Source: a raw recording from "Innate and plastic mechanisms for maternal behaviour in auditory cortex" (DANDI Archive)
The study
Isolated mouse pups emit ultrasonic distress calls made of repeated syllables. The authors imaged excitatory or inhibitory neurons in the auditory cortex of female mice during tones, recorded pup calls and altered calls, asking how much call sensitivity is innate and how pup experience and oxytocin shape it. 'Prototypical' calls have the most common interval between syllables.

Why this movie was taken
It is one of many recordings, collected to compare sound responses across cell types, calls and stages of experience. Mouse NV47 (C57BL/6) is a pup-naive virgin female at baseline; she was later co-housed with a mother and litter and tested for retrieval every 12 hours. In vivo two-photon imaging shows a calcium indicator (type not recorded) in inhibitory neurons; cells brighten as calcium rises with firing. Prototypical calls were played (the session name lists 71b, j6a and 61f), but sound times are not stored, so no change can be tied to a call. One grey panel, about 3.9 frames per second, 59 s: raw frames 689-922 of 1220. A 3-frame running mean (0.8 s) and slight smoothing blur fast changes. Contrast is fixed; motion and bleaching are uncorrected. Scale and orientation are unknown. The clip was not chosen for its content and may be uneventful.

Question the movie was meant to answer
How, if at all, does activity of inhibitory neurons in a pup-naive female change while prototypical pup calls are played?

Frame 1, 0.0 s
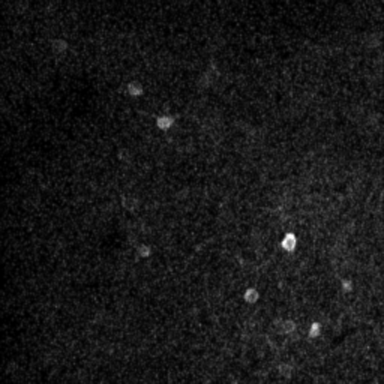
The inhibitory interneurons of this virgin female's auditory cortex are the only cells carrying the calcium indicator, so they appear as scattered somata, about a dozen, while the unlabelled excitatory majority forms the dark surround. Cortical interneurons generally receive thalamic and local excitatory input when sound arrives and release GABA onto neighbouring cells, limiting how strongly and for how long those cells fire. Spiking opens voltage-gated calcium channels, and the indicator reports the calcium that enters, lagging and smoothing the spikes. The experiment asks whether pup calls with the commonest syllable interval already recruit or suppress this inhibition before the female has any experience of pups.

At this moment the cells differ widely in signal. One soma is far brighter than the rest, with a bright cytoplasmic rim around a dimmer nucleus; a few others are intermediate, and several are barely above background. The dim nuclei suggest that the indicator is largely kept out of them, as expected in healthy expressing cells. The brightest neuron may be firing, but high indicator expression, high resting calcium or better focus would look the same in a single frame. Only changes over time within each cell can separate these, so this frame serves as a reference, not necessarily a resting state.

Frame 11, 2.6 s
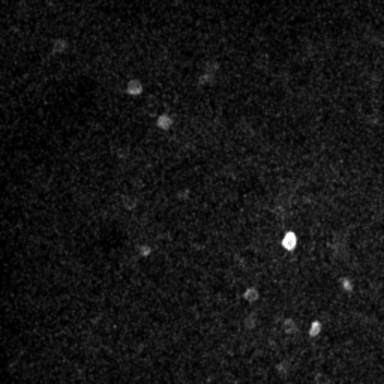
Several interneurons are probably firing more strongly, with calcium entering faster than pumps and exchangers can clear it. The brightest soma climbs by nearly half over the first 1.5 s and then stays high, which suggests continued spiking or slow clearance rather than a single brief burst. Its nuclear region brightens as well, probably with light from cytoplasm above and below, and a thin process, possibly a dendrite, becomes faintly visible leaving the soma. Two nearby smaller interneurons rise with it by 1.3–1.8 s, and so do one of the two medium-bright somata across the field and a small soma beyond it.

The increase is broad but not universal: the ring-shaped neighbour loses about a third of its signal, the other medium-bright soma changes little, and the diffuse glow of neurites does not build. That argues against a general rise in illumination and fits input that reaches some interneurons and not others, perhaps by subtype. A small shift in focus could still contribute. Whether a pup call drove the rise cannot be told.

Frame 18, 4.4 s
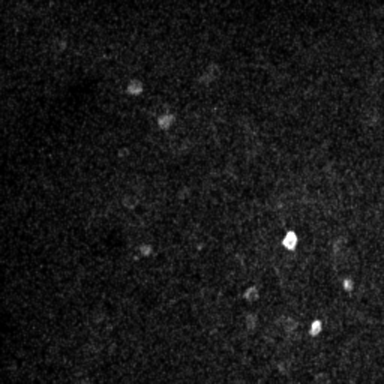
The lower companion of the brightest interneuron fires a strong new bout, its signal rising about 2.5-fold between 3.6 and 4.4 s, far beyond its earlier level. Calcium entry at that pace must outstrip clearance, as a burst of spikes would produce. The brightest soma and the other companion had also sagged until 3.1–3.6 s, as pumps and exchangers outpaced entry, and both climb again with it. The shared timing suggests common excitatory drive. In awake visual cortex, PV and VIP interneurons are strongly synchronised within their type (PMC6557841).

The activity is not confined to this group. The diffuse glow between somata, which comes largely from the neurites of many labelled interneurons, rises by about a quarter by 4.4 s, and the medium-bright neighbour and a small soma across the field brighten too. Somata shift slightly and faint processes appear, so a small change of focal plane may add to the effect. Yet the lower companion keeps its shape while its signal more than doubles, which favours calcium over movement.

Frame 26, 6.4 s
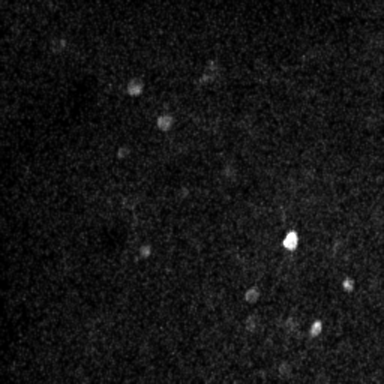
The shared bout ends and its members clear calcium at different times. The lower companion peaks near 4.6 s, holds to about 5 s and then loses over a third of its signal. The medium-bright neighbour across the field peaks about 0.5 s later and falls with it, while the other companion stays high until about 6.1 s before it begins to fade. That pace fits extrusion and uptake of calcium after firing slackens, plus slow unbinding from the indicator. Staggered endings do not rule out a common trigger; cells given the same input can fire for different lengths of time.

The brightest interneuron holds its signal and its dim nuclear region fills in by about 5.4 s, so calcium entry probably still matches clearance. Its rim is at the top of the display range, which hides further rises or small dips. The diffuse neurite glow subsides by 6.4 s, and the dendrite-bearing and ring-shaped cells change little.

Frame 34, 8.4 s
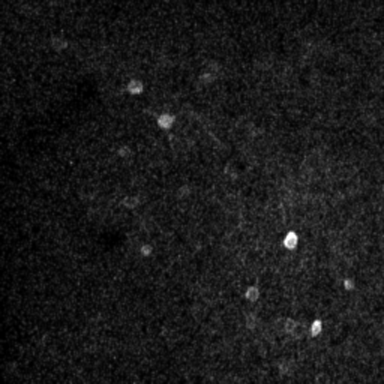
A field-wide wave of activity begins in the interneurons' neurites. The diffuse glow between somata, nearly flat until 7.7 s, rises by about a third by 8.4 s in every part of the field, while the blood-vessel shadows stay dark. Stray light or a drift in illumination is therefore unlikely, and calcium filling the dendrites and axons of many interneurons is the better reading. A long oblique neurite lights up beside the medium-bright cell with several processes, which I will call the dendrite-bearing cell.

Somata are joining. The brightest cell and its lower companion had been clearing calcium until about 7.7–8.0 s; the companion then doubles its signal by 8.4 s and the brightest cell starts to recover. The dendrite-bearing and ring-shaped cells brighten by about a third, whereas the other companion stays fairly low. A dim soma beside the lower companion is slightly clearer around 7.2–7.7 s and then settles. Some depth movement is possible, but it would not readily brighten the whole field at once.

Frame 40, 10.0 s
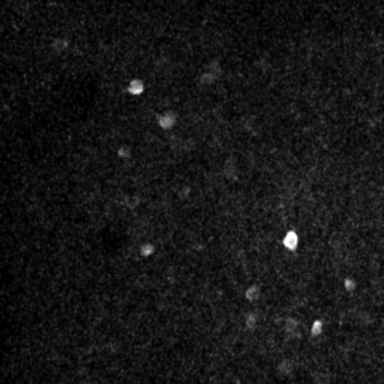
The wave in the neurites crests near 9.0 s and passes into the cell bodies. The diffuse glow, with the oblique neurite beside the dendrite-bearing cell, peaks at 8.7–9.0 s about 45% above its level before the wave and then fades. The dendrite-bearing and ring-shaped somata peak with it. The medium-bright neighbour, by contrast, more than doubles its signal by about 9.2 s and stays high, and a small soma far from the bright group and the brightest cell keep rising to 10.0 s while the glow decays.

Thin neurites have a large surface for their volume, so calcium rises and clears there faster than in a soma. In striatal cholinergic interneurons, too, neuropil signals lead the somatic ones (PMC6338468). The lower companion falls after 9.0 s as its firing slackens. A second faint segment near the oblique neurite at 9.5–9.7 s hints at some movement in depth, but the succession from neurites to somata suggests shared recruitment of many interneurons.

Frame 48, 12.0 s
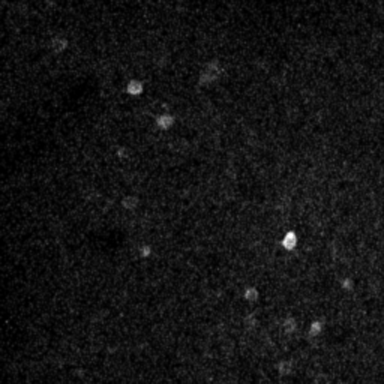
The interneurons that were recruited together now fall silent together. After about 11.2 s the brightest soma drops enough for its dimmer nucleus to show again, both smaller companions fade, and so do the medium-bright neighbour of the dendrite-bearing cell and the small somata across the field, some losing half their signal by 12.0 s. The most likely cause is a shared lull in firing, with pumps and exchangers clearing calcium from many cells at once. Less GABA would then reach neighbouring neurons.

The diffuse glow had already fallen back by 10.0 s, so the neurites cleared first and the somata last. The dendrite-bearing cell, which peaked with the glow, stays near its resting level and shows a thin process, and the dim soma beside the lower companion hardly changes; neither moves opposite to the others. The neighbour keeps the same internal pattern, a bright lower edge under a dimmer nucleus, as its signal falls, so falling calcium explains the decline better than a new focal plane. Slight movement remains possible.

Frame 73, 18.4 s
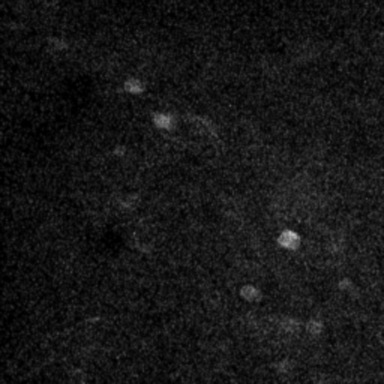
Activity sinks to a low across the labelled population, broken by one modest bout. Near 13.6 s the diffuse glow rises by about a sixth and the dendrite-bearing cell brightens with it, while the two smaller companions peak at 13.8–14.3 s and are fading again by 15 s. The brightest interneuron holds a plateau through this bout and then declines from about 15 s, losing some 60% by 17.2 s as pumps and exchangers clear its calcium. The companions, the medium-bright neighbour and the small somata across the field are all near their lowest at 17 s, so inhibitory firing is probably low throughout.

From 17.7 s the tissue slides sideways, perhaps because the mouse moved, and somata broaden and a curved neurite appears in the averaged image. Signals turn upward at the same moment: the diffuse glow climbs by about a quarter and the total signal of the brightest cell doubles, which blurring alone would not produce. A depth change during the slide could contribute, so renewed firing is likely but not secure.

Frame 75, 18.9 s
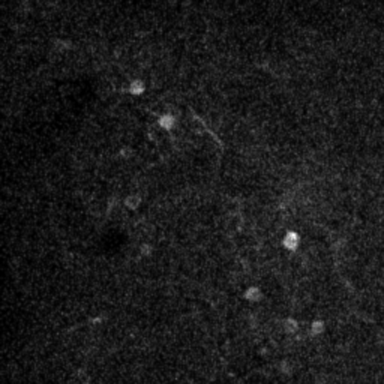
A strong bout of activity is spreading through the interneurons as the cortex settles. In half a second the diffuse glow of neurites gains nearly a quarter more, and the medium-bright neighbour, the lower companion and the dim soma beside it each gain some 40–50%. The dendrite-bearing and ring-shaped cells brighten by about a quarter. Calcium entering many dendrites and cell bodies at once would look like this, and if movement of the mouse began it, it fits other work in which VIP interneurons of auditory cortex are activated during movement (PMC6751373).

The somata also tighten from broadened shapes into compact outlines, so part of the visual sharpening is optical. These gains are in total signal, however, which blur does not change much. The brightest cell rises only slightly, and the other companion is still dim with a neurite showing beside it. The curved neurites noted at 18.4 s resolve into one nearly straight process, the same oblique neurite that lit up near 9 s; its curvature was probably motion blur.

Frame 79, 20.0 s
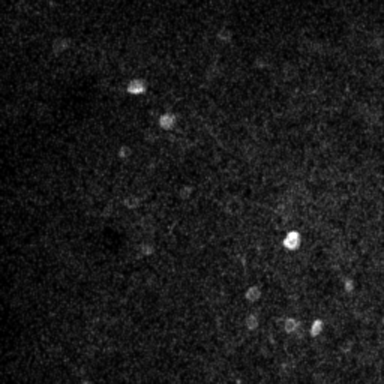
The activity passes from neurites into cell bodies, as it did after 9 s, but more strongly. The diffuse glow and the oblique neurite crest at 19.2 s, about 60% above the quiet level of 17 s for the glow, and then fade. Over the same second the somata fill with calcium: the brightest interneuron gains some 70%, both companions double or more, and the medium-bright neighbour nearly doubles. Two cells that had been almost inert join in, the dim soma beside the lower companion and the small soma next to the ring-shaped cell. The dendrite-bearing and ring-shaped cells, which peak with the glow, are already levelling off.

The neighbour brightens without changing its pattern; its lower edge is simply the part with most indicator. A return toward an earlier depth after the movement could add to these gains, and some faint somata do emerge as neurites fade. Even so, rises spread over cells of all shapes, with neurites leading, point to recruitment of most of the visible inhibitory population.

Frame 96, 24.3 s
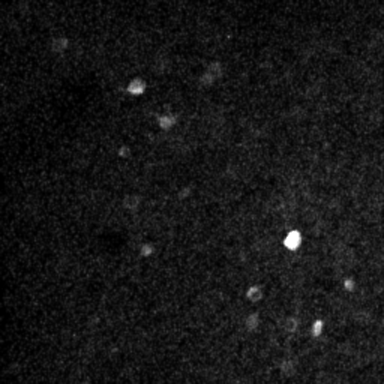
The recruited interneurons sustain their activity for about 4 s. The brightest soma stays at the display limit, so its further changes are hidden in the picture, and both companions remain high, the lower one still gaining. Other cells share the bout. The small soma next to the ring-shaped cell peaks near 20.5 s and again at 22.8 s, one small soma far from the bright group flares near 20.7 s, and another has doubled by 21.5 s. The neighbour of the dendrite-bearing cell dips and then rises again to a second peak near 23.3 s.

That second peak accompanies a smaller return of the diffuse glow around 23 s, when thin processes also show near the brightest cell, so a second volley of input probably prolonged the bout. Cells that responded early drop out: the dendrite-bearing soma is back to its usual level by about 21 s, and the dim soma beside the lower companion fades from its brief peak. Inhibition is therefore broadly raised, with some cells firing briefly and others for seconds.

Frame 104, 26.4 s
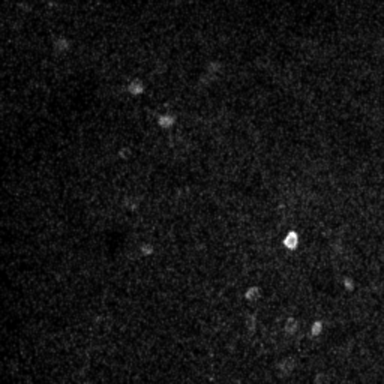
The long bout ends across much of the labelled population. Between 24.3 and 26.4 s the brightest interneuron drops off the display limit and its dimmer nucleus opens up, while the lower companion loses about 40% and the neighbour of the dendrite-bearing cell more than half. The small soma next to the ring-shaped cell and the small somata far from the bright group fade by about half too, and the diffuse glow falls back. The most likely explanation is that firing slackens in many interneurons together and pumps and exchangers clear their calcium over about 2 s, which would ease the inhibition they place on neighbouring cells.

Cells already near rest do not follow. The dendrite-bearing soma holds its signal and shows a faint process, and the dim soma beside the lower companion hardly changes. The other companion falls more slowly, with a brief pause near 25.6 s. The fading somata keep their outlines and the tissue slips only slightly, so a change of depth is a smaller part of the story, though not excluded.

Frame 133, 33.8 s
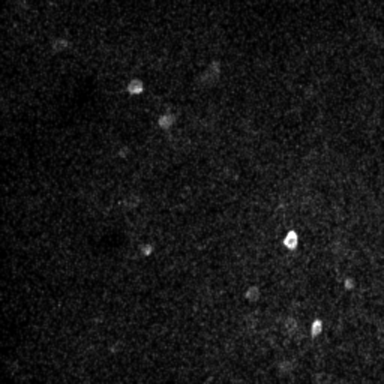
The interneurons pass through about 5 s of low activity and then fire together again. The brightest soma, both companions and the dendrite-bearing cell's neighbour reach a low by about 27 s and stay near it until 31.5 s, broken by small local rises around 29–31 s in the lower companion and in the small soma next to the ring-shaped cell. Processes of the dendrite-bearing cell show clearly around 27.6–28.9 s although little is happening in the somata.

At about 32 s the lower companion more than doubles within 0.8 s. The neighbour, the other companion and a small soma far from the bright group roughly double by 33–34 s, and the brightest cell gains about half. The diffuse glow rises slightly with the lower companion. The tissue slips sideways briefly at 31.5–32.3 s, so a small movement may have accompanied the start, but signals stay raised after it has returned, as calcium would. The ring-shaped cell and the dim soma beside the companion take little part, so recruitment is wide but incomplete.

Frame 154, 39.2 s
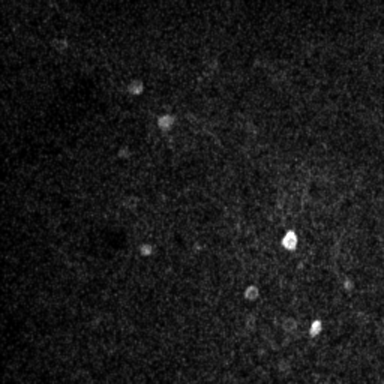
The bout begun near 32 s continues, lapses, and is followed by a new one. The brightest interneuron and its lower companion reach a second peak at about 34.8 s, with the other companion and the ring-shaped cell close behind. Firing then probably slackens, and calcium is cleared until 37.4–38 s, by when the brightest cell has lost half its signal. From 38 s both somata climb steeply: the lower companion roughly doubles and peaks by 38.9 s, and the brightest cell gains about 60%. The other companion rises briefly at 38.4 s and slips back.

By 39.2 s the activity is widening. The diffuse glow is up by more than a third, most strongly around the brightest cell, and the oblique neurite beside the dendrite-bearing cell shows again. The dendrite-bearing, ring-shaped and neighbouring somata are all brightening. No abrupt tissue shift precedes this rise, so calcium entering neurites of many interneurons is more likely than a jump to another depth.

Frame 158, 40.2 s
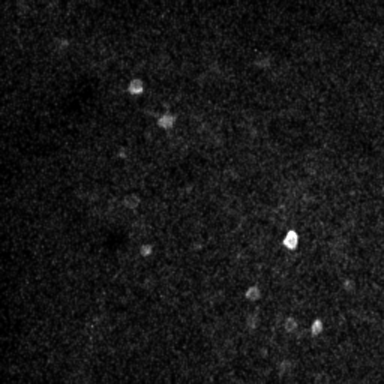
A field-wide wave crests and hands over from neurites to somata. The diffuse glow and the oblique neurite beside the dendrite-bearing cell peak at 39.4–39.7 s, the glow nearly 50% above its quiet level, and then subside as fine neurites clear calcium quickly. The ring-shaped and dendrite-bearing somata peak within about 0.5 s of it. The dendrite-bearing cell's neighbour goes on rising after the glow has turned, the sequence seen around 9 and 19 s, and the brightest interneuron keeps its calcium high with its rim at the display limit.

The lower companion, which fired before the wave, clears calcium steadily through this second, and the other companion dims too, so these two cells follow their own timing. The neighbour's bright lower edge grows in step with the rest of its soma, as it would if calcium rose in a cytoplasm unevenly filled with indicator. The dim soma beside the lower companion gains slightly. Most interneurons are thus recruited, though not in lockstep.

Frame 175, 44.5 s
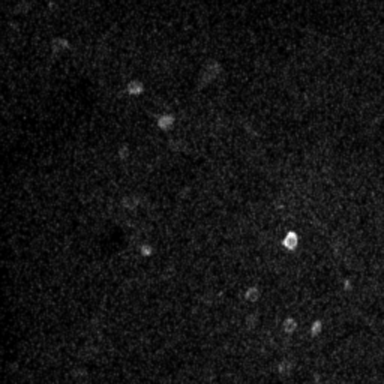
The somata recruited by the last wave shut down one after another. The dendrite-bearing cell's neighbour peaks near 40.7 s and a small soma far from the bright group near 41 s, and both lose about half or more by 42–43 s. The brightest interneuron stays at the display limit until 41.7 s, then dims and shows a clear nucleus by 44.5 s, although its rim remains bright. The lower companion declines to a low by 43.5 s, while the other companion rises to 41.5–42 s before fading. The ring-shaped cell, raised since the wave, holds until about 43 s and then halves. Pumps and exchangers probably clear each cell once its own firing stops, so a common start is followed by individual endings.

The diffuse glow stays low after 41 s, so no new volley arrives, apart from a small rise in the neighbour and the far soma around 44 s. A large faint cell body becomes visible beyond the dendrite-bearing cell, which itself keeps its signal, and the dim soma beside the lower companion gains a little. Slight depth movement may contribute to these changes.

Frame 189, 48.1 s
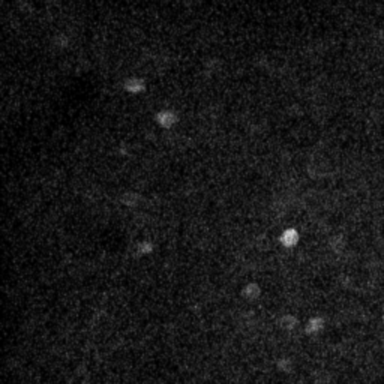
The interneurons reach a second shared low and then begin to rise as the tissue moves. Firing has probably slackened in most of them: the brightest soma loses about a third between 44.5 and 47.4 s, and the lower companion, the other companion and the dendrite-bearing cell's neighbour are all at or near their lowest around 46–47 s, with the diffuse glow at its floor. The dendrite-bearing soma keeps its moderate signal, as it has at other quiet times.

From about 47.4 s somata shift the same way and broaden, perhaps because the mouse moved, and some lose their dark nuclei. Total signals turn upward together: by 48.1 s the brightest cell has gained about half and the lower companion most of its lost signal, and the glow is up by nearly a quarter. Blur spreads light without adding any, so it cannot explain the gain, though a depth change could. The same pairing of movement with a rising glow occurred near 18 s. Filling of the nuclear region here is probably blur.

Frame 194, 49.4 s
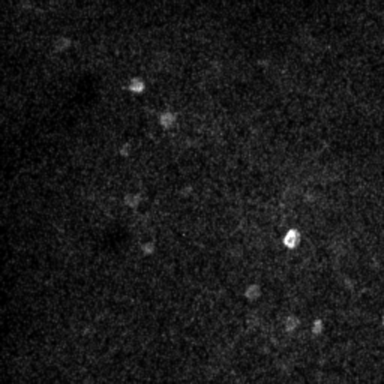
Activity is building across the field while the cortex moves and settles. The diffuse glow climbs by about another sixth, the neighbour of the dendrite-bearing cell gains some 70%, and the brightest interneuron about 45%. A dim ring of a cell far from the bright group, almost inert for most of the clip, grows clearly brighter, as does the dim soma beside the lower companion. Calcium entering many interneurons is the simplest account of rises that continue after the somata regain sharp outlines.

Movement makes the details uncertain. The brightest soma doubles into two overlapping outlines at 48.6–48.9 s, as averaging across a rapid displacement would produce, and by 49.4 s it is compact, with a very bright rim around a dark nucleus. Signals measured within that half second are least secure. The lower companion peaks near 48.6 s and then falls back by about a third, the dendrite-bearing soma stays level, and the other companion remains dim. The renewed activity is therefore broad but not uniform, and a shift in depth could exaggerate it.

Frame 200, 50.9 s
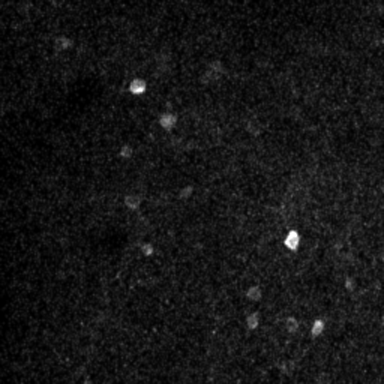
Another field-wide wave crests and spreads into cells that had seldom responded. The diffuse glow peaks at 49.9 s, nearly 50% above the 46 s level, together with the ring-shaped cell and a faint return of the oblique neurite near the dendrite-bearing cell; the dim soma beside the lower companion peaks just before. The dendrite-bearing cell's neighbour reaches its brightest of the clip so far at about 50.2 s. At 50.4 s two quiet cells far from the bright group follow, the dim ring and a faint soma beyond the neighbour, each about half as bright again as at 49.4 s.

As the glow fades, the lower companion gains some two-thirds and the small soma next to the ring-shaped cell more than doubles by 50.9 s. Neurites again lead and many somata follow, which is best read as calcium entering most of the visible interneurons. The brightest cell stays high, and the dendrite-bearing soma and the other companion change little. Slow drift after the movement may still alter which cells are in focus.

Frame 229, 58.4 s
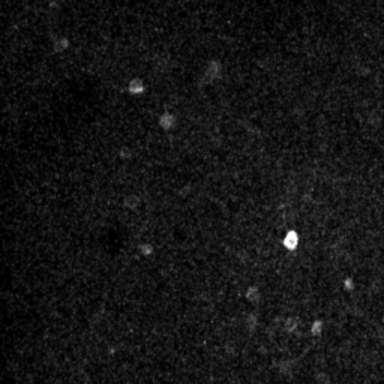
The wave's late responders peak and the population then winds down in smaller repeats. The lower companion, the small soma next to the ring-shaped cell and two small somata across the field all peak at about 52 s. The other companion, the small soma beyond the brightest cell, has been dim since the movement and now triples by 52 s. It stays raised to about 57 s, as continued spiking would allow, and then eases. The neighbour of the dendrite-bearing cell, which peaked early, has lost two-thirds by 53.8 s.

Two weaker shared rises follow near 54.4 and 56.8 s, each with a slight rise in the diffuse glow: the lower companion, the soma next to the ring-shaped cell and the neighbour brighten together, sink in between by 55.5 s, and weaken again by 58.4 s. The brightest cell dips at 52.7 and 55.3 s and recovers. The dim soma beside the lower companion stays level, so these cells are not trading places as they would if tissue rocked in depth. Coordinated bouts of firing are more likely, though some movement persists.

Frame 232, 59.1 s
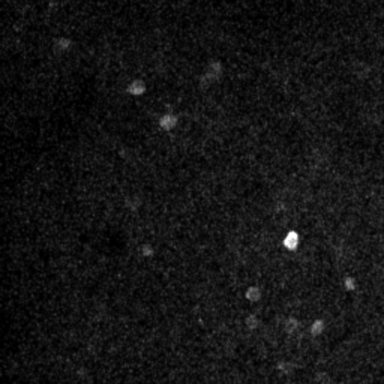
The interneurons show no shared bout in this last 0.7 s. The diffuse glow drifts slightly down, and the neighbour of the dendrite-bearing cell loses about a sixth of its signal while keeping its shape, as pumps and exchangers clearing calcium would produce. The brightest neuron also eases a little at the very end, with its rim still near the display limit. Two small somata far from the bright group fade.

A few cells go the other way. The ring-shaped cell and the dendrite-bearing soma each gain about a third, and the ring-shaped cell looks rounder and fuller; both tended to brighten early in previous bouts, but without a rise in neurite glow this could equally be a small change of depth. The other companion does not dim, and the lower one stays low. The clip therefore ends between bouts, with calcium still high in the brightest cell and modest, individual changes elsewhere.

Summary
In auditory cortex, interneurons generally receive thalamic and local excitatory input and release GABA, which limits their neighbours' firing. Spikes let calcium in, while pumps and exchangers clear it over longer times. Here some fifteen labelled interneurons were active in recurring shared bouts. The diffuse glow of their neurites rose across the field, most strongly at about 9, 19, 39.5 and 50 s, by roughly 45–60%, with smaller rises near 4.6, 13.6, 23 and 32.4 s. The dendrite-bearing and ring-shaped cells usually peaked close to the glow; the brightest cell and the dendrite-bearing cell's neighbour typically followed about 1 s later. Around the four large waves some twelve or thirteen of fifteen somata rose by at least 30%. Shared lows came near 17, 27–31 and 46–47 s. Cells ended their responses individually, and the two smaller companions often kept their own timing. The cortex moved abruptly around 17.7–18.7 and 47.6–48.9 s, just before two of the four large waves; the other two had no such displacement.

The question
The movie answers the question only partly. While prototypical calls were played at unrecorded times, inhibitory neurons in this pup-naive female were repeatedly recruited and released together, with separate cells varying in strength and duration. Fluctuations of somatic signals were correlated far beyond chance (mean pairwise correlation 0.30, against at most about 0.05 in 95% of time-shuffled comparisons), and patches without somata showed almost none. Movement in depth is an unlikely sole cause, because several somata kept nearly the same internal pattern while their signal tripled and because vessel shadows stayed dark; it cannot be excluded without a reference marker. Whether calls, spontaneous cortical activity or the animal's own movement drove the bouts cannot be told. Brief responses could be blurred, and the brightest cell was often at the display limit.

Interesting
1. Neurite glow led most somata, by about 1 s in the brightest cell and the neighbour. Neurites may simply fill and clear faster, or synaptic input may reach dendrites before it drives spikes in the soma. In striatal cholinergic interneurons the neuropil signal also leads the somata and mainly reflects collective spiking (PMC6338468). Confidence in the order is high, in its cause low. Faster imaging with paired somatic recording would test it.

2. Some interneurons joined nearly every bout, while two faint cells rarely did. Subtypes could explain this: in visual cortex PV and VIP interneurons are highly synchronised, whereas a subgroup of somatostatin cells is uncoupled from its neighbours (PMC6557841). Confidence in uneven coupling is moderate, in subtype low, because faint cells are noisy. Subtype labelling after imaging would test it.

3. Two large waves followed abrupt tissue displacement. Movement or arousal could have driven them, since VIP interneurons of auditory cortex are activated during movement (PMC6751373), and such bouts could mask or mimic call responses. Confidence in the displacement is high, in its role low to moderate. Face and body video with motion-corrected, sound-timed imaging would separate state from sound.

